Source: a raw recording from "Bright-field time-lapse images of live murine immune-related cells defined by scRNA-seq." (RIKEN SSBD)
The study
The depositors filmed single live mouse cells, then isolated each with an automated cell picker and assigned its type by single-cell RNA sequencing. One set covers three cell lines (T cell, leukemia, hematopoietic progenitor), the other primary blood mononuclear cells.

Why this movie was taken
It is one of many recordings linking label-free images to sequenced cell type, and was not chosen for a particular event. The target is assigned to the leukemia line; the three lines were apparently imaged as a mixture (inferred from the file name). Any other cell in view is of unknown type, and no label marks the target. Greyscale bright field, one focal plane, 20x objective; brightness is optical contrast and depends on focus, not a reporter. 30 frames, 1 min apart, 0 to 29 min. Field 32 x 32 µm, 0.08 µm per displayed pixel after 4x enlargement; fixed contrast, no frames dropped or averaged. The crop appears re-centred on the target in each frame, so travel across the dish cannot be read and neighbours may shift. No treatment is recorded; medium, temperature and substrate are unknown.

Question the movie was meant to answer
What do the shape, texture and behaviour of a cell of this line look like over half an hour without labels, and do they change?

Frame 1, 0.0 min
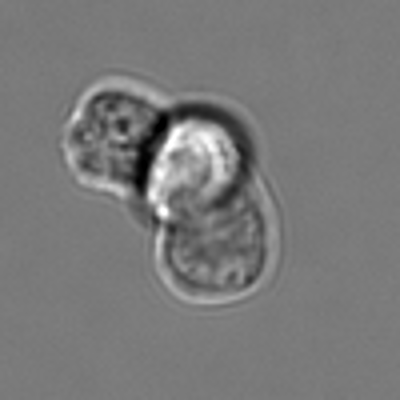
These are live, suspension-type mouse blood-lineage cells, and the target, later sequenced, belongs to a leukemia line. In such cells a contractile actin-myosin cortex beneath the membrane sets the outline. Where it weakens or detaches, pressure can push out a bleb; where actin polymerises, the edge can protrude. The nucleus usually fills much of the cell, with organelles packed around it. The movie asks how stable this form and texture are over half an hour without any recorded stimulus.

At the start the target is part of a tight cluster about 20 µm long with three lobes, each roughly 7 to 10 µm across. That size suits two or three small cells pressed together, though one frame cannot exclude lobes of a single cell or a late division. The middle body refracts strongly, with a bright interior and dark rim, so it is probably rounder and raised above the others, partly overlapping the lower lobe. The lower lobe has a smooth, continuous margin and fine texture, consistent with an intact membrane under even tension. The upper lobe is more coarsely granular, with dark spots that could be vesicles or other organelles, and its outer edge is slightly uneven. Which body is the sequenced cell is unclear, as is whether they adhere or merely touch.

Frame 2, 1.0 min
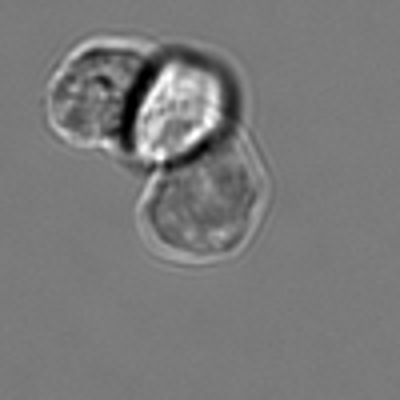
The three bodies stay in contact while their cortices and contents rearrange within a minute, as expected of live cells with active actin-myosin. The middle body now has a sharp dark boundary facing the lower lobe, where the two blended before. This favours a separate cell pressed against its neighbour over a lobe of one shared cell, though a slight change in tilt or height could also expose that edge, and a late division is still not excluded. Its interior pattern has changed too, which may be the cell rolling or its contents moving.

The lower cell has lost its even curve and become more angular, with a corner on the side away from the upper lobe. Uneven cortical tension or weak local protrusion could do this, and no distinct bleb is visible. The upper lobe's outer edge is smoother and its dark spots have rearranged, one now arc-shaped, consistent with organelles shifting through the focal plane. Whether the contacts are adhesive remains open.

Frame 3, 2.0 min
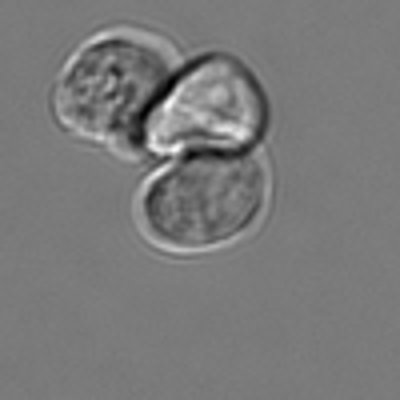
The middle cell is deforming, not just rolling: within a minute its upright oval has become a wedge, with a blunt end facing outward and a narrower end lodged between its two neighbours. Its border along the lower cell is now broad and slightly indented, as if a soft cortex were yielding to that cell. Active cortical contraction or a push from its neighbours could both do this. Its thinner dark rim and less glaring interior suggest that it has flattened or settled closer to the focal plane, so part of the new shape may be a change in tilt.

The lower cell has lost its corner and regained a smooth oval outline, so that angularity was brief and reversible, as fluctuating cortical tension would allow. The upper cell is rounder, and its granules have rearranged again. A small pale bulge sits at its base beside the junction; a bleb or thin protrusion is possible, but a faint edge was already there a minute ago.

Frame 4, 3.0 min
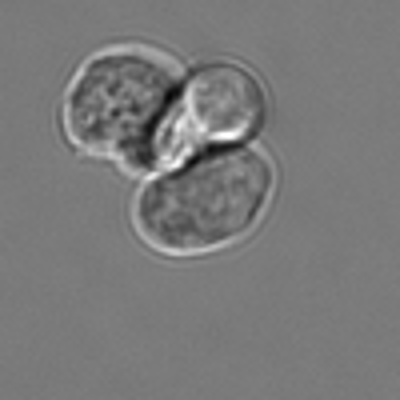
The middle cell has divided its volume into two unlike parts within a minute: a smooth, nearly spherical body about 6 µm across at its outer end, and a narrow, ridged part still wedged between its neighbours. Its footprint has shrunk by about a fifth while the upper cell's is slightly larger, so contents are being redistributed, perhaps partly into that neighbour, rather than an outgrowth forming. Cortical contraction in the narrow part probably wrinkled its surface and drove cytoplasm out of it. In migrating leukocytes a similar form arises with a rounded body and a contracted rear, but no travel can be read here. A large bleb, or a second cell previously hidden by overlap, could also give this outline.

The lower cell has become a more tilted oval, and its contact border now runs obliquely along the middle cell, consistent with yielding to its new shape. The upper cell's basal bulge persists and now contains dark texture, favouring a cytoplasm-filled protrusion over a brief clear bleb.

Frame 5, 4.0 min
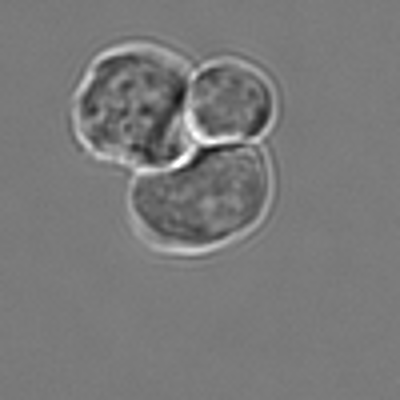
The middle body is emptying while the upper cell swells: over two minutes its footprint has nearly halved, from about 63 to 34 µm², and the upper cell's has risen from about 54 to 67 µm². Cytoplasm passing between two lobes of one cell would do this, though a change in tilt or height would also alter both outlines. What remains is a compact, round body about 6.5 µm across, and the ridged bridge has largely gone. Either its narrow part retracted, or the ridges were a folded edge of the upper cell that has now spread and smoothed. The second fits slightly better: the remaining faintly streaked sliver lies within the upper cell's outline, and the round body has grown little. The round body now has a pale rim and darker interior like its neighbours, so it has probably settled nearer their focal plane.

The upper cell's basal bulge has merged into a continuous convex margin, favouring a broad cytoplasm-filled protrusion over a separate bleb. The lower cell yields to both neighbours, its contact face flattened against the round body and indented by the upper cell. Its granules remain finer than the upper cell's coarse dark spots.

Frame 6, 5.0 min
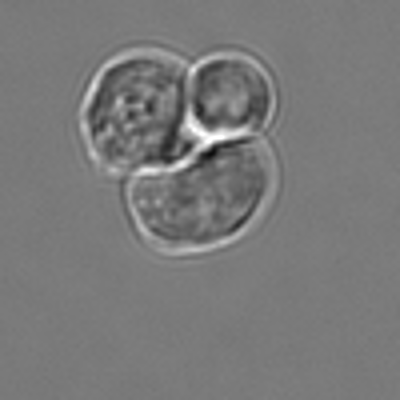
The three cells are packing more closely, and their shared borders are shifting as soft cortices under tension would allow. The border between the upper and lower cells has lost much of its downward bulge and now runs more obliquely to the three-cell junction. The lower cell has advanced there into a bean shape, also swelling slightly on its side below the round cell. Either it is pushing in or the upper cell's base is withdrawing.

The streaked sliver has shrunk to a small dark-textured wedge, set off from the upper cell's body by a straighter dark line. It could be a thin edge of that cell or the last of the round cell's narrow part, so my preference at 4 minutes for the upper cell is weaker.

The upper cell's scattered dark spots have given way to a tight central group amid finer streaks, and the round cell's centre is paler. Organelle movement could explain both, but so could rolling or a small focus shift.

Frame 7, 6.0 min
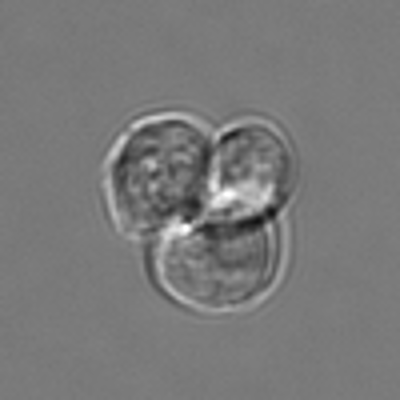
The middle body swells again, and it now appears to overlap the lower cell, ending the side-by-side packing of a minute ago. It has changed from a near-sphere to a taller body, about 8 µm along its axis toward the lower cell, and its footprint has risen from about 31 to 44 µm². Its base is strongly refractive with a sharp, dark, convex border. The lower cell has lost its bean shape, and its visible part is shorter and narrower, so some of it probably lies beneath its neighbour. The middle body may have refilled and extended over it, or the lower cell may have slipped under; tilt would add to either effect. The similar dark border at 1 minute suggests that this overlap can recur.

The dark wedge beside the upper cell is no longer separate, and streaked material now lies within the middle body's base. This favours the middle body as its source, against my preference at 4 minutes.

The upper cell is only slightly smaller, while its granules disperse again and its outer margin becomes slightly faceted, consistent with uneven cortical tension. No bleb or separation is visible.

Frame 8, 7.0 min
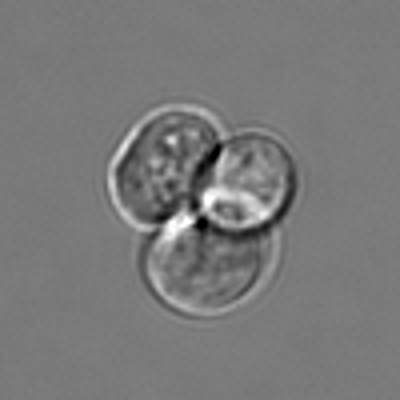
The overlap between the middle and lower cells is now much clearer. The middle body's base holds a lens-shaped zone, its arched inner edge lying about where the lower cell's round outline would continue beneath. The streaked material there is therefore probably the two cells seen through each other, which weakens my 6-minute view that it belonged to the middle body alone. A vacuole or membrane fold could look similar. The middle body has also broadened to about 7 by 8 µm, as refilling or a roll would allow.

The upper cell loses about an eighth of its footprint as the middle body broadens, reversing the exchange seen from 2 to 4 minutes. It goes from a slightly faceted round form to a smooth, slanted oval with a straighter outer flank. Its granules gather along the middle, leaving a smoother margin. Cortical tension pulling in its sides could shift organelles inward and press cytoplasm into the middle body, though rotation would give a similar view. The lower cell's double margin on its side below the middle body has widened into a pale crescent, either a thin edge or tilt. No bleb or separation appears.

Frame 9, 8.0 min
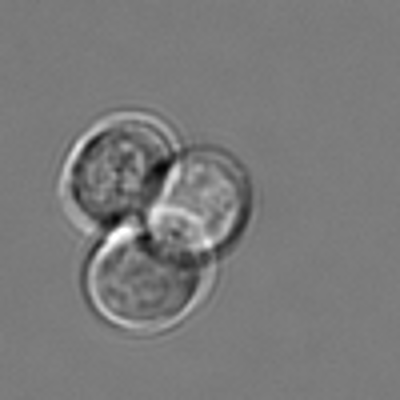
The upper cell rounds up within a minute, its slanted oval returning to a near-circle about 9 µm across including its rim, and its straight outer flank disappearing. It also keeps shrinking as the middle body grows: since 5 minutes its footprint has fallen from about 66 to 49 µm² while the middle body's has risen from about 31 to 58 µm². Seen twice in opposite directions, this trade favours two lobes sharing cytoplasm over two separate cells. Height and tilt affect both outlines, and a second rim now lies inside the upper cell's outer margin, so the evidence is not decisive. Its granules are fainter and spread more widely but stay on its side of the border.

The overlap of the middle and lower cells persists and seems slightly deeper, about 4 µm. The arch inside the middle body still continues the lower cell's rounded outline, making a vacuole or membrane fold less likely. The middle body's base has lost its sharp dark border for a mottled edge, perhaps because it has tilted or settled, while its face toward the upper cell has straightened. The lower cell keeps its smooth outline and pale crescent. All three remain in contact, without blebbing or separation.

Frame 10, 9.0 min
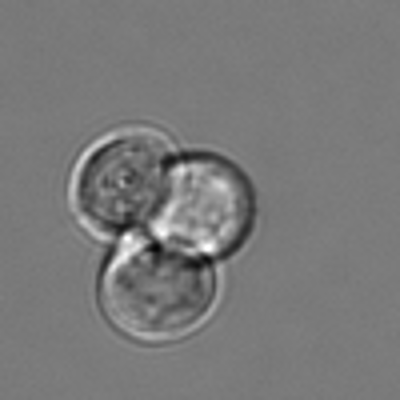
The middle and lower cells largely lose their overlap within a minute, returning toward side-by-side packing. The arch inside the middle cell's base is gone, leaving only a thin dark band along the border. Such rapid loss fits two cells sliding or tilting apart better than a vacuole disappearing, and shows again that their overlap is reversible. The middle cell's outer rim is thicker and darker and its interior brighter, so it has probably rolled or risen relative to the focal plane, which could itself have uncovered the border.

The upper cell now bulges into the middle cell, whose straight face has become concave, as a softer or less tense cortex would allow. Its inner second rim has faded and its texture is roughly concentric around a central spot, perhaps organelles, though a focus change could produce this.

The lower cell tapers toward the upper cell at their junction, possibly drawn up by contact or by a small protrusion. Its pale crescent has narrowed, favouring tilt over a stable thin edge. Contact persists.

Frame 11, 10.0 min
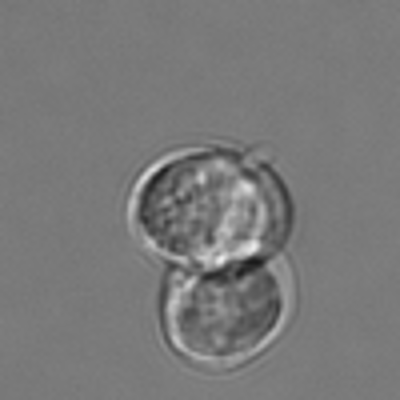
The middle body is being drawn toward the upper cell, and within a minute their side-by-side contact becomes a deep overlap. The pair's combined length falls from about 14 to 12 µm. Against the lower cell, the upper cell's outer edge has hardly moved, whereas the middle body's outer edge has come in by more than 2 µm. A single oval about 11 µm long now seems to span both, with only a crescent of the middle body showing beyond it. The upper cell's coarse granules fill the outer half, and the other half is brighter. Withdrawal of a lobe by cortical contraction would do this, in line with the earlier trade in size; the two sliding over each other or tilting would too. The crescent and the notch beside it show that any merging is not complete.

At that notch a small pale projection, about 2 µm long, now extends outward. It could be a bleb, a thin protrusion or a membrane fold caught between the bodies, and its origin is unclear.

The lower cell's taper has blunted, and its pale crescent below the middle body has widened again, with a slight angle in the outline. This fits repeated tilting or a thin, flexible edge. The cluster stays together.

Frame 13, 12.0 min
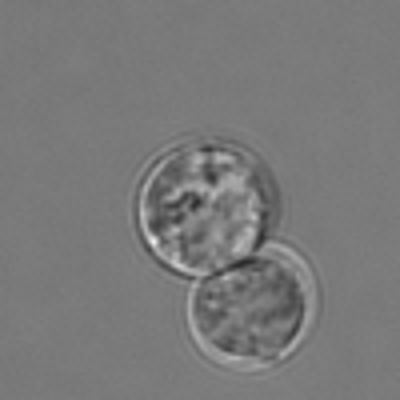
The three-lobed cluster has become two rounded bodies in contact, because the middle body has almost disappeared into the upper cell's outline. The pair's length has kept falling, from about 12 µm at 10 minutes to 11 and then 10.5 µm. At 11 minutes the exposed crescent and pale projection were already gone, though a bright inner zone still marked where the middle body had been. That zone now blends into coarse mottling across a circle about 10.5 µm wide, leaving only a faint shadow along its former outer side.

The middle body was probably a large lobe of the upper cell, now drawn back by cortical tension: the two had already exchanged size, and the circle is about as wide as their combined volumes would need. It could instead be stacked above or below the upper cell, as in the earlier reversible overlaps with the lower cell. Fusion or engulfment is possible but unshown.

The lower cell rounds to about 10 µm and shifts around its neighbour, while their contact shortens from roughly 8 to 5 µm. Cortical tension overcoming weak adhesion could do this, as could rolling.

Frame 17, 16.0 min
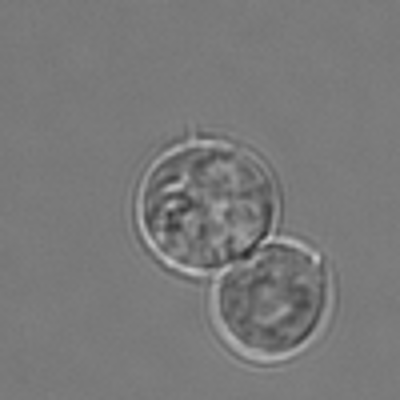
The cluster now behaves like two rounded cells in steady contact, and the upper one has probably taken back what I called the middle cell. For four minutes that body has not reappeared, whereas its earlier overlaps reversed within a few minutes. The faint outer shadow has gone, and the upper cell has one nearly even rim about 10.5 µm across, without the clear inner outline a stacked cell should give. The two earlier bodies' combined volume, if roughly spherical, would fill a sphere of 10 to 11 µm, and each had grown as the other shrank. My "middle cell" was therefore probably a lobe, withdrawn by cortical contraction; fusion, engulfment or hidden stacking remain possible.

The recording has stayed centred on this upper cell since 10 minutes, so it is probably the tracked target. Earlier it centred on the lower cell (1 to 5 minutes) and then the middle body (8 and 9), so the tracking may have switched bodies.

The upper cell keeps its dark granules clustered on one flank, suggesting an organelle-rich region beside the nucleus. The lower cell swings slightly around it over an approximately 5 µm contact. At 16 minutes a fine spike on the upper cell and a bright kink on the lower could be small membrane protrusions, but each is newly visible.

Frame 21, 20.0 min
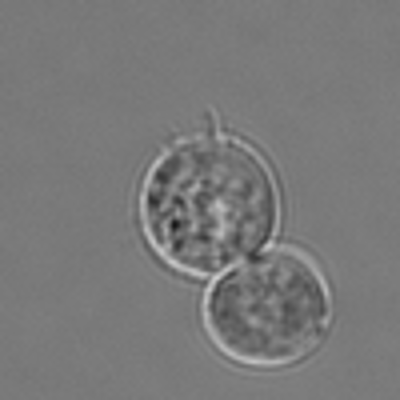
The pair has settled into a stable two-cell form, but the upper cell's surface stays active on its side away from the lower cell. Fine projections recur there at changing places and strengths, all within about a quarter of the outline, and by 20 minutes one is a curved process about 2.5 µm long. This supports the spike at 16 minutes as real membrane. It is probably a filopodium, a long microvillus or a retraction fibre; separate short-lived processes, or one that bends in and out of focus, would fit. In polarised leukocytes microspikes and microvilli concentrate at the cell poles (PMC7073024), so this quarter may be such a pole. At 17 minutes a shallow cap also lifts along this side and is gone a minute later, consistent with a brief bleb or ruffle.

The upper cell stays about 10.5 to 11 µm across. Its dark granules reshuffle but remain on one flank, so neither the cell nor this organelle-rich region has turned much. The lower cell's kink fades within a minute, and small irregularities appear elsewhere on its rim, suggesting transient surface activity. The contact holds near 5 µm. The middle body still has not reappeared, further favouring a withdrawn lobe.

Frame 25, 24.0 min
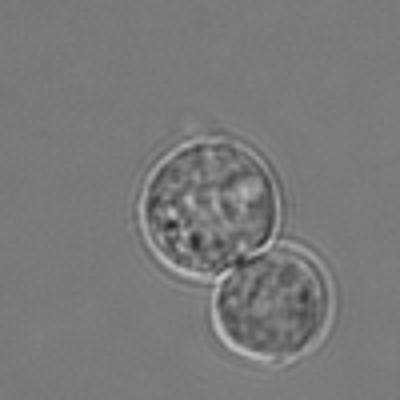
The contact holds while both cells keep reworking their surfaces. At 21 minutes the upper cell's 2.5 µm process gives way to a fainter fringe of fine processes further round the same side, and by 22 that is gone too. A pale break then appears in its rim on the granule-rich flank at 22 minutes and a thin uneven cap on the opposite flank at 23. By 24 its margin is smooth apart from a faint tuft back on the usual side, so these look like short-lived blebs, ruffles or fine processes.

The lower cell widens a granule-free crescent between its dark body and outer edge at 21 minutes, which narrows and later reappears as a double rim. Similar crescents have come and gone on this cell since the early overlaps. Membrane detaching from the cortex and filling with clear fluid, then being recaptured, would do this; tilt could too. Its body also changes from a broad oval to a rounder form.

The upper cell's dark granules shift toward the contact but stay on the same general side. A small dark spot persists within the roughly 5.5 µm contact, where it has been visible since at least 16 minutes. It could be overlapping membrane, or a midbody remnant if these are sisters, though their unlike textures lend that little support.

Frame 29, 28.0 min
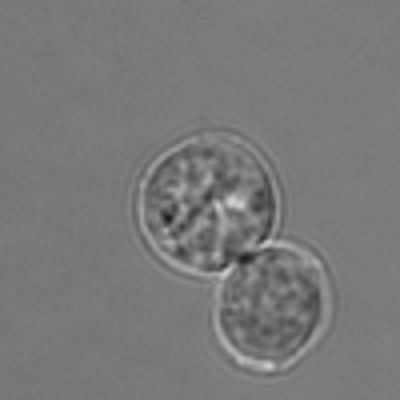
The upper cell's surface activity shifts from place to place along the side facing away from the lower cell. At 26 minutes a step with a tiny spike breaks its outer margin. At 27 a small notch lies about 3 µm further round toward the granule-rich flank, and by 28 only a thin, clear cap remains, back near the first site. One shallow bleb or ruffle creeping along a weakly anchored cortex could link the first two, but the cap's return and the earlier back-and-forth shifts fit separate local events better. All of these again fall within the same quarter of the outline, which favours a lasting active pole.

The lower cell's clear margin widens at 26 and 27 minutes on more than one side, then narrows to leave a slightly angular edge. This weakens tilt as the sole cause and favours a flexible, organelle-free layer around its body.

The contact holds near 5.5 µm until 27 minutes, then shortens to about 4.5 µm. Its dark spot persists, so a stable structure there is more likely. The granules stay on their usual side, while a new pale line inside the upper cell could be a nuclear fold, aligned organelles or a hidden cell edge.

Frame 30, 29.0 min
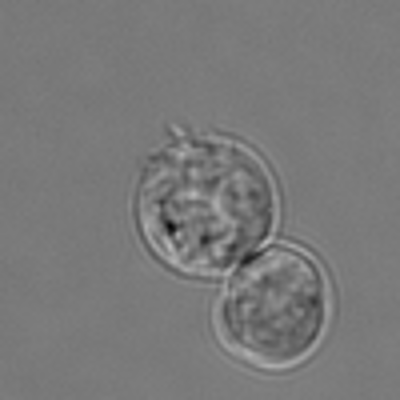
The upper cell puts out a fine process again on its outer side, between the sites of the 26- and 27-minute events. The process is about 2 µm long and tilted outward, and the rim beside it is broken and rough. A filopodium, microvillus or retraction fibre would fit. Its place supports repeated local events within one active pole, with no travelling wave needed.

Inside, the pale line has become an arc around a finer-textured zone, 4 to 5 µm across, with two dark spots. This may be an off-centre nucleus with nucleoli, opposite the dark granules, though a vacuole or focus change could look similar.

The lower cell loses its angular edge, and its clear margin narrows on one side while widening on the other, as if its body shifted within a flexible outer layer. The contact stays near 4.5 µm, its dark spot now a short bar.

Over half an hour, then, gross form settled into a two-cell pair while surface and contents stayed active.

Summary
These suspension-type blood-lineage cells probably owe their shape to a contractile actin-myosin cortex balanced against internal pressure, with contact of unknown strength holding neighbours together. From 0 to 9 min, three bodies stayed in contact while changing outline within minutes. The upper and middle bodies traded size: from 2 to 5 min the middle one's footprint fell from about 63 to 31 µm² as the upper one's rose from 54 to 66 µm², and by 8 min both had reversed. The middle body also overlapped the lower cell reversibly at 6 to 8 min. Between 9 and 12 min its outer edge drew in until it vanished into the upper cell's outline, and it did not reappear. The upper cell then measured about 10.5 to 11 µm across, close to the size expected from the combined volumes. The middle body was therefore probably a lobe of the upper cell, withdrawn by cortical contraction; tilt, height and the distinct rims at 4 and 8 min keep a separate cell possible. From 16 min the two rounded cells stayed paired over a 4.5 to 5.5 µm contact. The upper cell made fine processes that came and went within one quarter of its outline, its dark granules stayed mostly on one flank, and the lower cell's clear margin widened and narrowed.

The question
The movie answers it partly. The cells here do change over half an hour: gross shape shifts by the minute early on (0 to 12 min), then stays nearly round (16 to 29 min), while internal texture and surface detail keep changing. The upper cell is coarsely granular, and the lower one is smoother and finer in texture. The 4, 8, 12, 20 and 29 min frames show this best. The recording is centred on the upper cell from 10 min to the end, so that cell is probably the sequenced one. This is not certain, because it centred on the lower cell at 1 to 5 min and the middle body at 8 and 9 min, and the tracking may have switched. Three lone cells of the same line, recorded in other wells, differ widely: two crawl with large, changing lobes and fine processes, and one stays mostly round with brief blebs. Large, quickly withdrawn lobes are thus within this line's range, but one recording cannot show what is typical. One focal plane also leaves rolling, stacking and true deformation partly unresolved.

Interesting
1. *Size trade and merging of the upper and middle bodies (2 to 12 min).* Lobe withdrawal fits best; furrow regression after a failed division, fusion, engulfment or stacking could also end this way. I am confident that the body disappeared, and moderately so that it was a lobe. Membrane and nuclear dyes with z-stacks would separate these, and the target's sequencing data could be checked for a mixed-line doublet.

2. *Recurring fine processes on one quarter of the upper cell (16 to 29 min).* They may mark a polarised surface domain, since leukocytes carry microspikes and microvilli at their poles (PMC7073024). I am fairly sure that they recur in one sector, and unsure which pole it is. Faster imaging with live actin and ezrin reporters would test it, followed by actin or myosin inhibition.

3. *Persistent dark spot within the contact (from at least 16 min).* It could be overlapping membrane, an adhesion site or a midbody remnant between sisters. Confidence is low, and the cells' unlike textures give sisterhood little support. Staining for midbody and adhesion proteins, or filming from before division, would help decide.

